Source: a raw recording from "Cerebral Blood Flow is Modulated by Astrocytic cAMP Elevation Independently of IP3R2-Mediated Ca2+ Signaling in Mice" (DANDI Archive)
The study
The authors ask whether raising cAMP in mouse cortical astrocytes changes blood vessel diameter, and whether this needs calcium release through the IP3 receptor type 2 (IP3R2). bPAC, a bacterial enzyme that makes cAMP under blue light, is expressed in astrocytes by AAV. The collection also has control mice, IP3R2 knockouts, startle and whisker stimulation for comparison.

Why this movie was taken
It is one of several recordings of astrocyte calcium around a blue-light pulse, not chosen for what it shows. Awake male mouse with bPAC, about 10 weeks; somatosensory cortex from above, one-photon macroscope. A red astrocyte calcium indicator brightens as calcium rises; vessels are dark and single cells are not resolved. Left: fluorescence, fixed contrast. Right: smoothed brightness change from the first 14 s (mid-grey none, white brighter, black dimmer; -30.8% to +30.8%). Blue light at 14.2-15.2 s; the even flash then is light leak. Excerpt 0-89.4 s, about 0.6 s per frame, each averaging 3 raw frames. Blood volume, movement and bleaching also alter brightness; motion and bleaching are uncorrected. Scale not recorded; the picture may be rotated or mirrored.

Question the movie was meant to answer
Does the astrocyte calcium signal change after the blue-light pulse in a bPAC mouse, and if so when, where and in which direction?

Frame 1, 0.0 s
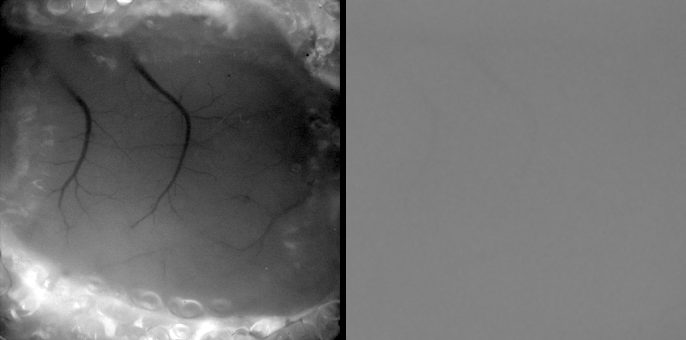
Astrocytes fill the somatosensory cortex seen here through the cranial window, and their fine processes and endfeet tile the tissue and wrap its vessels. The cells are not resolved, so the diffuse glow between vessels is pooled signal from the calcium indicator in many astrocytes, plus background. Blood absorbs light, so the pial vessels stand out dark: two large trunks taper into fine branches over the cortex, though whether they are arteries or veins cannot be told from this frame. The bright rim is probably bone, cement and tissue at the window edge, not astrocyte activity.

In astrocytes generally, Gq-coupled receptors, for example those for noradrenaline released during arousal, drive IP3 production and calcium release from the endoplasmic reticulum, largely through IP3R2. Here bPAC will bypass receptors and make cAMP directly under blue light, testing whether cAMP alone moves calcium and, in the wider study, vessel diameter.

Now, about 14 s before the light, the astrocyte network is near its baseline: the change map is almost uniformly mid-grey, with no calcium wave or hotspot. The larger vessels are only faintly darker, probably from slight brain movement or blood-volume fluctuation in the awake animal rather than calcium.

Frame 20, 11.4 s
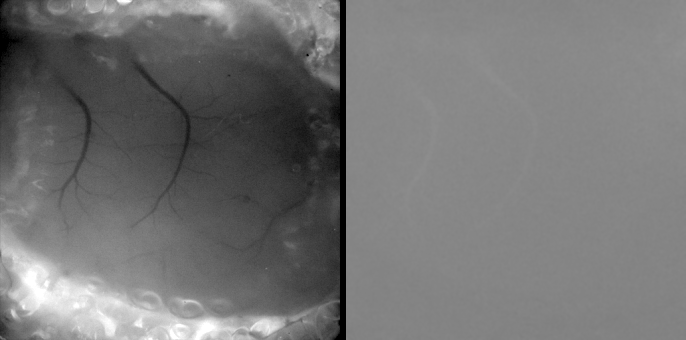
The astrocytes stay near their resting calcium level through most of this pre-light period: no wave or hotspot appears in the change map. bPAC has had no blue-light pulse yet, so these fluctuations are the background against which any cAMP effect must be judged.

The latest frame is brighter across the cortex, by about 2%, just after a marginally dimmer moment at 9.6 s. The two large vessels also flip from faintly darker than baseline at the start to faintly brighter at 7.8 s and again now. Because the vessel lumens contain no astrocytes, brightening along them points to less light-absorbing blood or slight constriction. The fine branches and the trunks lose contrast in equal proportion, whereas defocus would blunt the fine branches first, so a focus change is unlikely. A barely detectable sideways shift at 10.2 s suggests the awake mouse stirred. A weak, widespread astrocyte calcium rise with arousal could therefore add to the diffuse brightening; in other work, astrocyte calcium rises shortly after movement begins (PMC10089924). One frame cannot show that.

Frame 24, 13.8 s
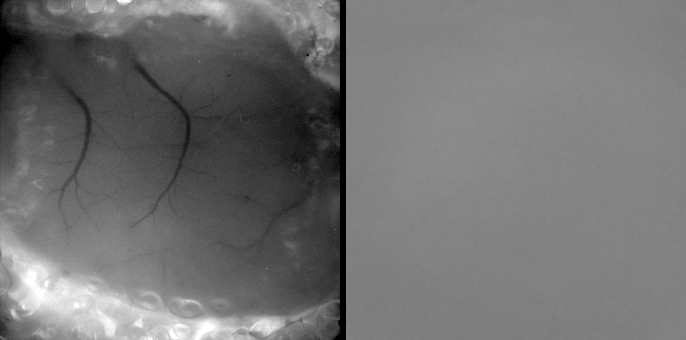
The astrocytes reach the light pulse slightly above rest: the cortex-wide rise of about 2% that began at 11.4 s lasts through 12.6 s, when it peaks near 2.4%, and still stands at 1.7% in this last frame before bPAC is switched on. No wave or hotspot stands out.

The bright outline along the two large vessels weakens by 12.0 s and is essentially gone by 12.6 s, while the tissue stays up. Vessel and tissue therefore separate: blood in the trunks probably returned to its earlier absorption, while something else kept the cortex bright. By 13.8 s the lower bone and cement rim is back at baseline, so the remaining rise belongs mainly to the cortex. That fits a weak, shared astrocyte calcium rise after the mouse stirred, though lower blood volume in the unresolved capillaries could do the same.

This sets the test: a response to cAMP should outlast the light-leak flash and clearly exceed a swing of about 3%, ideally in tissue between vessels rather than along them.

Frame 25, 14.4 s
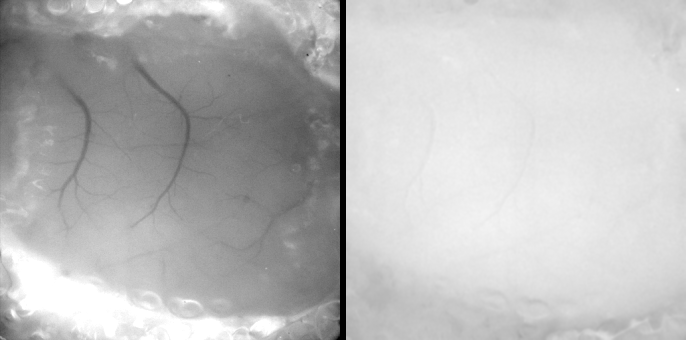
BPAC in the astrocytes is now being switched on: blue light activates its flavin-binding light sensor, and the attached cyclase should begin making cAMP from ATP. Neither step is visible here, because cAMP is not imaged. In neurons, a cAMP-gated current driven by bPAC peaked about 1.2 s after the light began and took 10 s to fall by half (PMC8522238), so any calcium response could outlast the pulse.

The whole field, bone and cement rim included, jumps at once, the cortex by roughly a quarter and the lower rim by about 16%. Most of this step is best read as the expected light leak. In a control mouse from the same collection the flash was even, about 12% over both cortex and rim. The extra gain over cortex here could be the start of the indicator's response, or simply different light scattering by this window; the leak hides which.

The two large vessels gain slightly less than the surrounding tissue, and fine branches stand out more sharply. Haemoglobin absorbs blue light strongly, which probably explains both, so this is not evidence of dilation.

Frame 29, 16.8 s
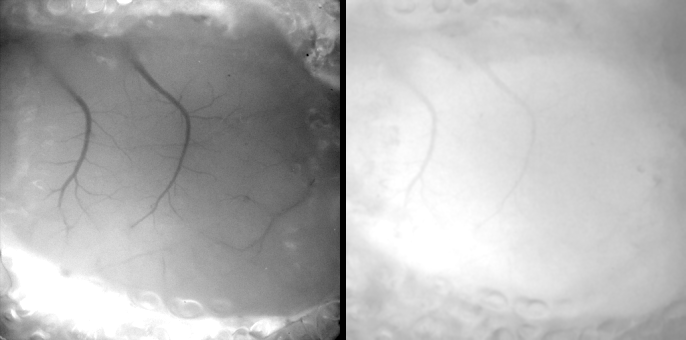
The astrocytes now appear to raise their calcium: the pulse ended at about 15.2 s, yet the cortex stays roughly 17-30% above baseline while the far corners of the bone and cement rim fall to about 4%. An uneven pattern already shows through the leak at 15.0 s. Between 15.6 and 16.2 s the signal grows in the dark, reaching about 34% around the lower left vessel, beyond the change map's limit, before easing by 16.8 s. No travelling wavefront appears. The lower rim beside the brightest cortex also climbs to about 17%, probably scattered cortical fluorescence.

Growth after light-off argues against leak. A photoactivated red indicator should also only fade: in purified R-GECO1 that state decays with a half-life of 0.6-0.9 s (PMC3586699), although the indicator here is not named. In one control mouse of this collection the signal was back at baseline within a frame of light-off, which weakens leak, photoactivation and startle as the main cause and favours bPAC. Whether cAMP acts through IP3R2 cannot be seen. The regional peak could reflect uneven expression or uneven light.

The large vessels gain less than the tissue, as expected for lumens without astrocytes. Their contrast keeps deepening at 16.8 s while the tissue is already dimming, so more absorbing blood may be joining in.

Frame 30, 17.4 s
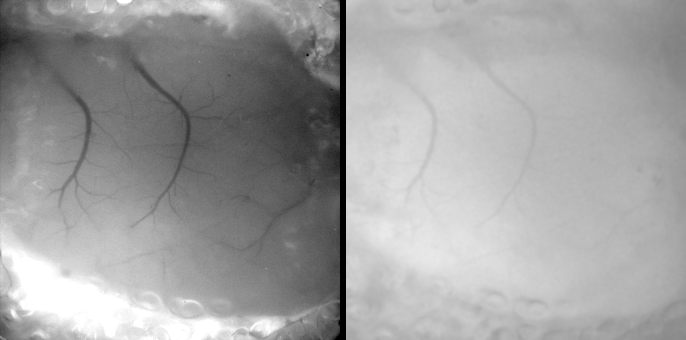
The astrocyte signal is now past its peak: in one step the cortex falls from about 22% to 16% above baseline, still about 22% around the lower left vessel and 12% on the far side. It fades almost everywhere at once, and no wavefront moves outward, so this looks like a shared decline rather than calcium spreading to new cells.

If it is calcium, pumps in the endoplasmic reticulum and plasma membrane are probably clearing it faster than it is released. The drop is quick for astrocytes, whose responses typically last several seconds, so blood could be taking part of the light.

The vessels support that. Their contrast against the tissue is now at its strongest, about 25% above rest in the right vessel and 35% in the left, although the tissue signal peaked over a second earlier. A simple difference between calcium-bearing tissue and empty lumen should have been greatest at the tissue peak. The trunks darken with the fine branches, and sharper focus would favour the fine branches, so rising blood volume is the better reading. Neither vessel measurably widens.

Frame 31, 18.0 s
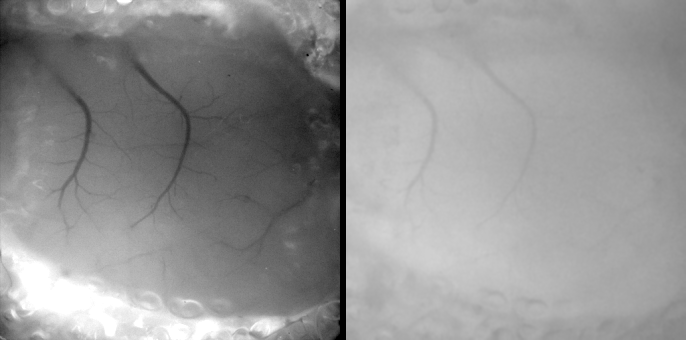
The astrocyte signal keeps falling, from about 16% to 11% above baseline in 0.6 s, again losing a little over a quarter of its height. Cortex around the lower end of the left vessel still holds the most, about 16%, and the far side the least, about 8%, so the response is shrinking in place, with no front passing between astrocytes. If this is calcium, reuptake and extrusion are still outpacing release, and cAMP, which probably outlasts the pulse, is not holding calcium at its peak.

Part of the window rim dims along with the cortex. That is probably scattered cortical fluorescence, but it leaves room for a shared non-calcium component such as blood absorption.

The two large vessels remain much darker against their surroundings than at rest, by about 23% on the right and 30% on the left, only just past their strongest contrast. Blood is therefore probably taking part of the signal, so the true calcium decline may be slower than it looks. The vessels do not measurably widen. The tissue is still above baseline, so there is no undershoot yet.

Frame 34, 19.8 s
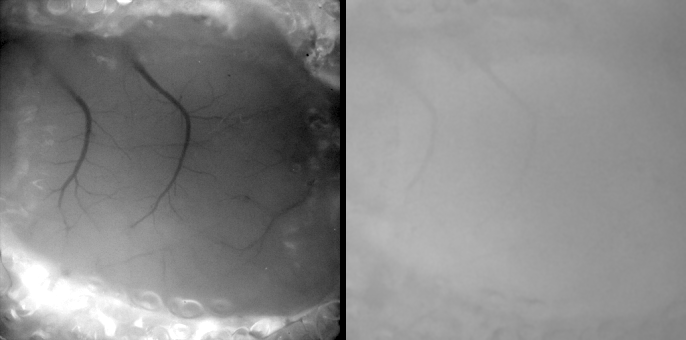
The astrocyte signal is still falling toward rest, but more slowly: the cortex drops from about 11% to 7% above baseline over 1.8 s, where the previous 0.6 s step alone cost about 4%. If this is calcium, clearance would slow as cytosolic calcium nears its resting level, so the shape is expected, although it does not identify calcium by itself.

Astrocytes around the lower end of the left vessel and along the adjacent window margin keep the most signal, about 11%, while the far side is near 4%. The decline again happens in place, with no wave.

Vessel outlines also fade in the change map. Their contrast falls by more than half, to about 10-13% above rest, while the tissue signal falls by only a third. They came up later than the tissue and are now going down faster, which fits a brief rise in absorbing blood that is already receding. Measured widths sit about 2-4% above rest, too close to the noise to call dilation. No undershoot is visible.

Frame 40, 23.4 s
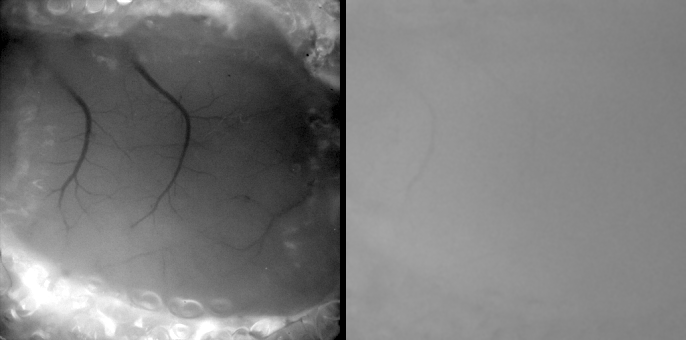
The astrocyte signal did not simply decay to rest: it rebounded, then fell again. From about 7-8% above baseline, the cortex climbs over roughly 1.5 s to about 11% at 21.6 s, then drops quickly to around 4%, with about 6% left around the lower left vessel and 1% on the far side. The added 4% is only slightly more than the swing of about 3% before the light, so it need not be a second effect of the pulse. It is stronger in cortex than in the lower rim, so it probably arises in the tissue.

Relaxing photoactivated indicator should not rebound. A weaker calcium release, driven by cAMP or by arousal, is one candidate, and a barely detectable sideways shift at 20.4 s suggests the mouse stirred as the rise began. The vessels are close to their resting contrast at the peak, about 2-7% above it, unlike at 18.0 s, when an equally bright cortex went with vessels 23-30% darker than usual. The late darkening of the vessels therefore did not repeat with this hump. No wave, measurable vessel widening or undershoot is visible.

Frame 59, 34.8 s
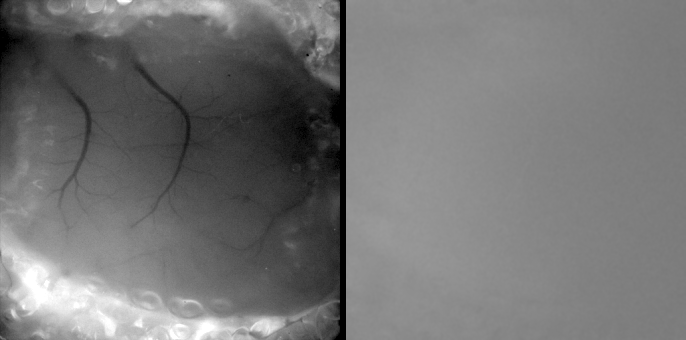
The astrocyte signal has come close to its resting level but still fluctuates. Averaged over the cortex it falls to about 1% above baseline at 25.2 s, makes a small hump of 2-3% at 26.4 s, rises to 5-6% at 28.8 s, returns to about 1% by 33.0 s and is now near 2%. None of these spreads as a wave.

Beneath the humps, a regional difference remains. Cortex around the lower left vessel, which responded most to the pulse, stays about 4% above the far side, a difference that was absent before the light; the far side itself is at baseline or just below. A gap that persists between the humps looks like a slow tail of the pulse response. It appears in three other recordings of bPAC mice from this collection and not in a control mouse, so lingering cAMP holding astrocyte calcium slightly up is plausible, although local blood volume could contribute.

The humps could be rounds of calcium release and reuptake, driven by arousal or by lingering cAMP. At 28.8 s neither large vessel leaves a clear trace in the change map, and the tissue does not measurably shift. The vessels show no firm widening.

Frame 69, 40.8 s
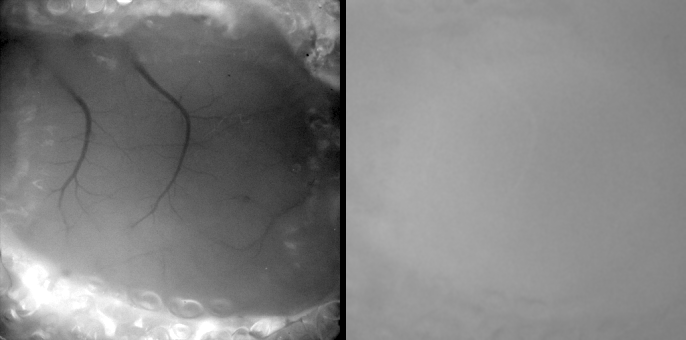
The astrocyte signal is rising again after several quiet seconds. The cortex stays about 2-3% above baseline until 39.6 s, with only a slight bump near 39.0 s, then reaches roughly 6% by 40.8 s. The rise is strongest around and between the two large vessels, where the total reaches 8-10%, and weaker toward the far side and lower rim, with no visible wavefront.

This rise roughly matches the one at 28.8 s. Recurrence about 25 s after the pulse fits spontaneous or arousal-linked calcium release at least as well as lingering cAMP. A barely detectable sideways shift at 39.6-40.2 s suggests the mouse stirred just before, and astrocyte calcium is known to rise shortly after movement begins (PMC10089924).

Calcium is probably not the whole story. The right-hand vessel now leaves a faint bright trace at its bend. The fine branches lose contrast no more than the trunks do, which speaks against a focus change; less absorbing blood could brighten both vessel and tissue. No vessel measurably changes width.

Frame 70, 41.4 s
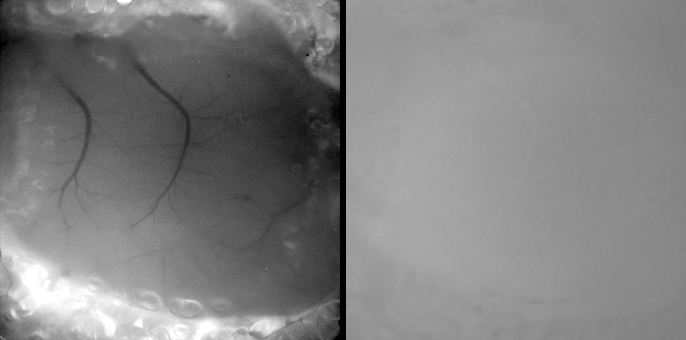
The astrocyte signal has stopped rising and is holding on a short plateau: the cortex stays about 6% above baseline, slightly below its level 0.6 s earlier. It remains highest around and between the two large vessels and lowest toward the far side, with no advancing front. If this is calcium, release and clearance are roughly in balance at the top of this small hump, though one frame step cannot establish a turning point.

What does change is the right-hand vessel: its faint bright trace now runs above and below the bend, so this stretch gains slightly more than neighbouring tissue. A lumen has no astrocytes, so the excess probably comes from less light-absorbing blood or slight constriction; the tissue has not measurably shifted or lost fine detail. The vessel does not measurably narrow, and the left one leaves no clear matching trace. Some of this late rise may therefore be vascular, and as a brief hump it remains weak evidence for a cAMP effect.

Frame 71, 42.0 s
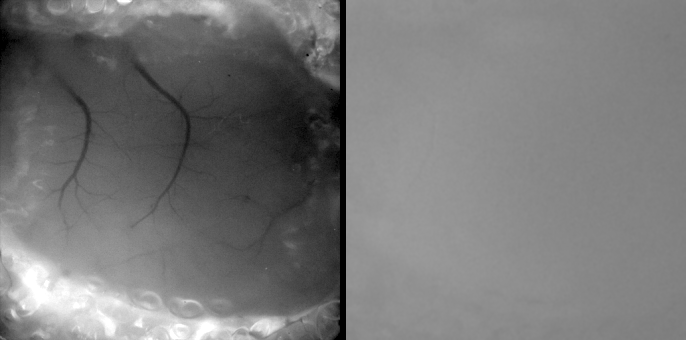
The astrocyte signal is now falling after its brief plateau: the cortex drops from about 6% to 3% above baseline in one 0.6 s step. The fall is broad and clearest around and to the left of the left vessel, with no front moving across the tissue. If this is calcium, clearance now exceeds release, but so fast and uniform a drop is quick for astrocytes.

The right-hand vessel loses its bright trace in the same step, and the left one leaves a barely visible dark line. Here tissue and vessels reverse together, unlike before the light, when the vessel traces vanished by 12.6 s while the cortex stayed bright. Blood returning to the surface would darken both at once and so probably supplies part of this drop; the tissue does not measurably shift. Neither vessel measurably widens. Cortex around the lower left vessel stays about 4% above the far side, as it did before this hump, so the slow tail is unchanged and the hump itself adds little evidence for a cAMP effect.

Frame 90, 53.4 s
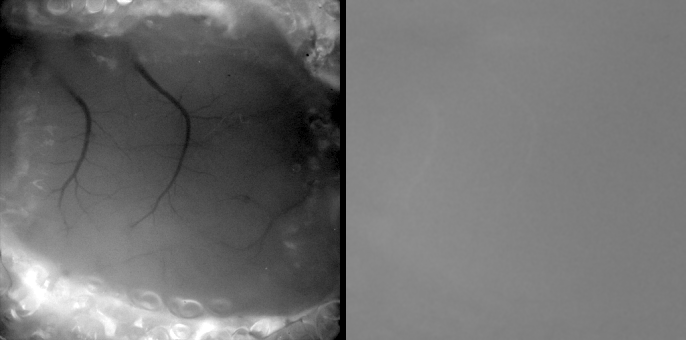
Most astrocytes have settled close to their pre-light calcium level. Averaged over the cortex, the signal drops from about 3% to baseline by 43.8 s, rises weakly to 1-2% around 48.0 s, then stays within about 1% of baseline through 53.4 s. No wave, hotspot or undershoot appears. The exception is regional: cortex around the lower left vessel is still 2-3% above its pre-light level and 3-4% above the far side. That gap has narrowed only a little in 20 s, so a small, slow tail of the response persists almost 40 s after bPAC activation.

The vessels now behave differently from the tissue. From about 50.4 s, and still at 53.4 s, faint bright lines follow both large vessels, clearest along the left one, while the surrounding cortex stays flat. Less light-absorbing blood or slight constriction could cause this, although neither vessel measurably narrows. The fine branches lose contrast only as much as the trunks, and the tissue does not measurably shift, so movement or focus explains it poorly.

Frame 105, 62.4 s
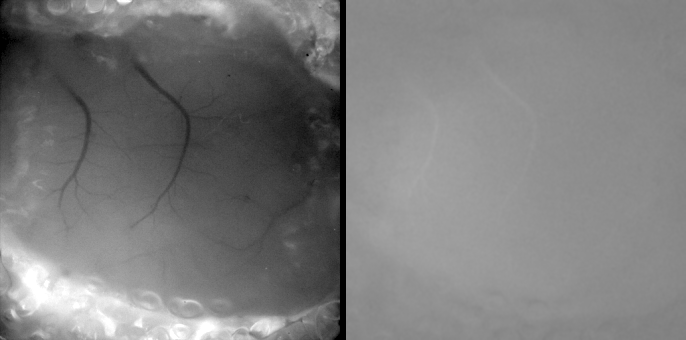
The astrocyte signal is rising again, about 47 s after the pulse. The cortex stays within about 1% of baseline and dips just below it at 59.4 s. It then climbs to about 2% at 61.2 s and 5% at 62.4 s, with nearly 8% around the lower left vessel. The rise reaches the far side almost as strongly, without a visible front, so it is more even than the response to the pulse. Synchronous calcium release, for example after noradrenaline during arousal, is one candidate; such a long delay makes a direct cAMP effect less likely.

Both large vessels now leave their clearest bright traces so far, which calcium in surrounding astrocytes cannot easily explain. Less light-absorbing blood or slight constriction would brighten lumen and tissue together, but neither vessel firmly narrows. The image makes a barely detectable sideways shift at 62.4 s, so the mouse is probably moving, yet the fine branches lose contrast only in step with the trunks, which speaks against defocus. An arousal episode that changes both calcium and blood fits best, and the calcium share remains unknown.

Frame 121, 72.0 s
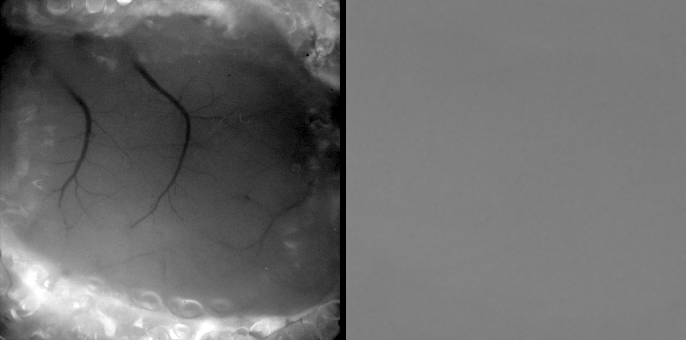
The astrocyte signal has come back down to its pre-light level after the longest rise since the pulse response. The cortex holds roughly 5-7% above baseline from 62.4 to 67.2 s, highest at 65.4 s around the lower left vessel. It eases to about 3% at 69.0 s and 2% at 70.2 s, then reaches baseline by 72.0 s, with no receding front. From 59.4 to 65.4 s the far side gains almost as much as the lower left cortex, about 7.5% against 9%, so a signal shared by the whole cortex, such as noradrenaline during arousal, fits better than a local effect of bPAC. A plateau of about 5 s also fits an astrocyte calcium transient better than the briefer hump near 41 s did.

Calcium is still not separable, though. Both large vessels keep bright traces throughout the plateau and lose them only by 72.0 s. Small sideways shifts recur until about 69.6 s and then stop, so the mouse was probably moving, and a temporary fall in absorbing blood would reverse in the same way.

The lower left cortex now sits only about 1% above the far side, so the slow regional tail of the pulse response has nearly gone almost a minute after the light.

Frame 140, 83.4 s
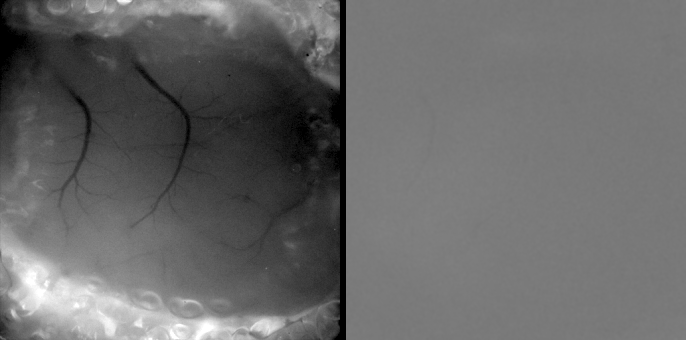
The astrocyte signal now fluctuates slightly below its pre-light level. The cortex falls from baseline at 72.0 s to almost 4% below it at 73.8 s, stays 2-3% below until 81.0 s, then returns to about baseline within 1.2 s, slightly higher around the lower left vessel, and is 1-2% below again at 83.4 s. Each change is broad, with no wave.

This is the first clear cortex-wide dip since the pulse, but it is shallow and reverses, so it is weak evidence for cAMP lowering calcium. Bleaching may be lowering the floor, though it cannot produce the recovery; blood volume rising after an arousal episode, or lower resting calcium after the 62-67 s rise, could add a temporary dip. The upper stretch of the right vessel measures about 5% wider at 72.6-74.4 s, the other stretches less, which hints at blood returning but is close to the limit of measurement.

The recovery at 81.6 s comes with a barely detectable sideways shift, so the mouse probably stirred again. Faint bright vessel traces come and go at 75.6, 79.8 and 81.6 s, and the left vessel turns slightly dark at 83.4 s. Almost 70 s after the pulse, the lower left cortex is within about 1-2% of the far side, so little of the regional tail remains.

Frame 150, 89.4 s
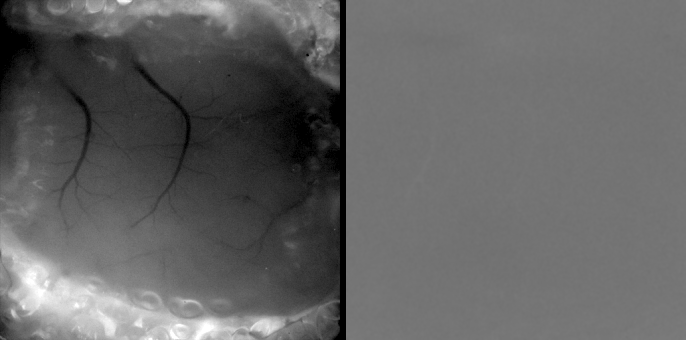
The astrocyte signal ends the excerpt slightly below its pre-light level. The cortex returns to about baseline from 84.6 to 86.4 s, marginally higher around the lower left vessel, then falls almost uniformly to about 3% below by 88.2-89.4 s, with no wave. This second dip matches the one at 73.8 s, so a lower floor from uncorrected bleaching is plausible, with small swings of calcium and blood volume on top. A late cAMP-driven fall in calcium cannot be excluded, but nothing here requires it, and a control mouse ended lower still.

Bright traces accompany the brief recovery, yet the left vessel is faintly bright again at 89.4 s while the cortex stays dim, so vessel and tissue signals are partly independent. Neither vessel shows a firm change in width.

Overall, the one standout response is the cortex-wide rise just after the pulse, strongest around the lower left vessel and mostly gone within 10 s, followed there by a tail of 3-4% over the far side that has now disappeared. A control mouse showed neither the rise nor the tail, which favours bPAC and cAMP over leak, startle or indicator photoactivation, although one control recording cannot settle it.

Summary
Astrocytes release stored calcium, largely through IP3R2, when receptors for signals such as noradrenaline are activated; here, bPAC makes cAMP directly under blue light. Before the pulse, the pooled astrocyte signal swung by about 3% and was still 2% up when the light came on. Light leak then hid most of the signal. After light-off the cortex brightened further, to about 25% on average and 34% around the lower left vessel at 16.2 s. It fell to 7% by 19.8 s, rebounded to 11% at 21.6 s and reached 1% by 25.2 s. Vessels were darkest against the tissue at 17.4-18.0 s, over a second after the tissue peak, which suggests a brief rise in absorbing blood. Cortex around the lower left vessel then stayed 3-4% above the far side until about 65 s. Broad rises to 5-7% returned at 28.8, 40.8 and 62-67 s, and dips of 3-4% followed at 73.8 and 88-89 s. Nothing spread as a visible wave, and no vessel firmly changed width.

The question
Yes, the indicator signal rises after the pulse. It grows from 15.0 s, peaks at 16.2 s and has mostly faded by 25.2 s. It covers the cortex, strongest around the lower left vessel and weaker on the far side. A small regional tail lasts for roughly 50 s; averaged over the cortex, the signal is back near baseline between later humps. The slight deficit at 89.4 s may be bleaching.

Timing, place and direction are clear. In one control mouse the signal returned to baseline at once after the pulse, while bPAC mice all brightened, so leak, startle and indicator photoactivation are unlikely main causes. Blood still alters the signal, this movie does not test IP3R2, and one control is few.

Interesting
1. Lower left cortex stays 3-4% above the far side for about 50 s, then the gap closes. Lingering cAMP may hold astrocyte calcium slightly up where the response was strongest. Three other recordings of bPAC mice show such a tail and a control does not, so confidence that it follows the pulse is moderate; that it is calcium is less certain. IP3R2 knockouts and a calcium-insensitive reference fluorophore would test this.

2. Vessels darken most after the tissue has peaked. Raised cAMP or calcium may draw in blood within 2-3 s, or blue light may act on vessels directly. The delay also appears in another recording of this mouse but less clearly in the others, so confidence is low to moderate. Two-wavelength haemoglobin imaging and two-photon vessel diameter would decide.

3. The rebound at 21.6 s and the rises at 40.8 and 62-67 s come with tiny image shifts, as did the pre-light swing. Astrocytes may be responding together to noradrenaline when the mouse moves; in other work, astrocyte calcium follows movement onset (PMC10089924). Confidence is moderate for the link to movement, low for the calcium share. Pupil and movement tracking with noradrenaline-sensor imaging would help.

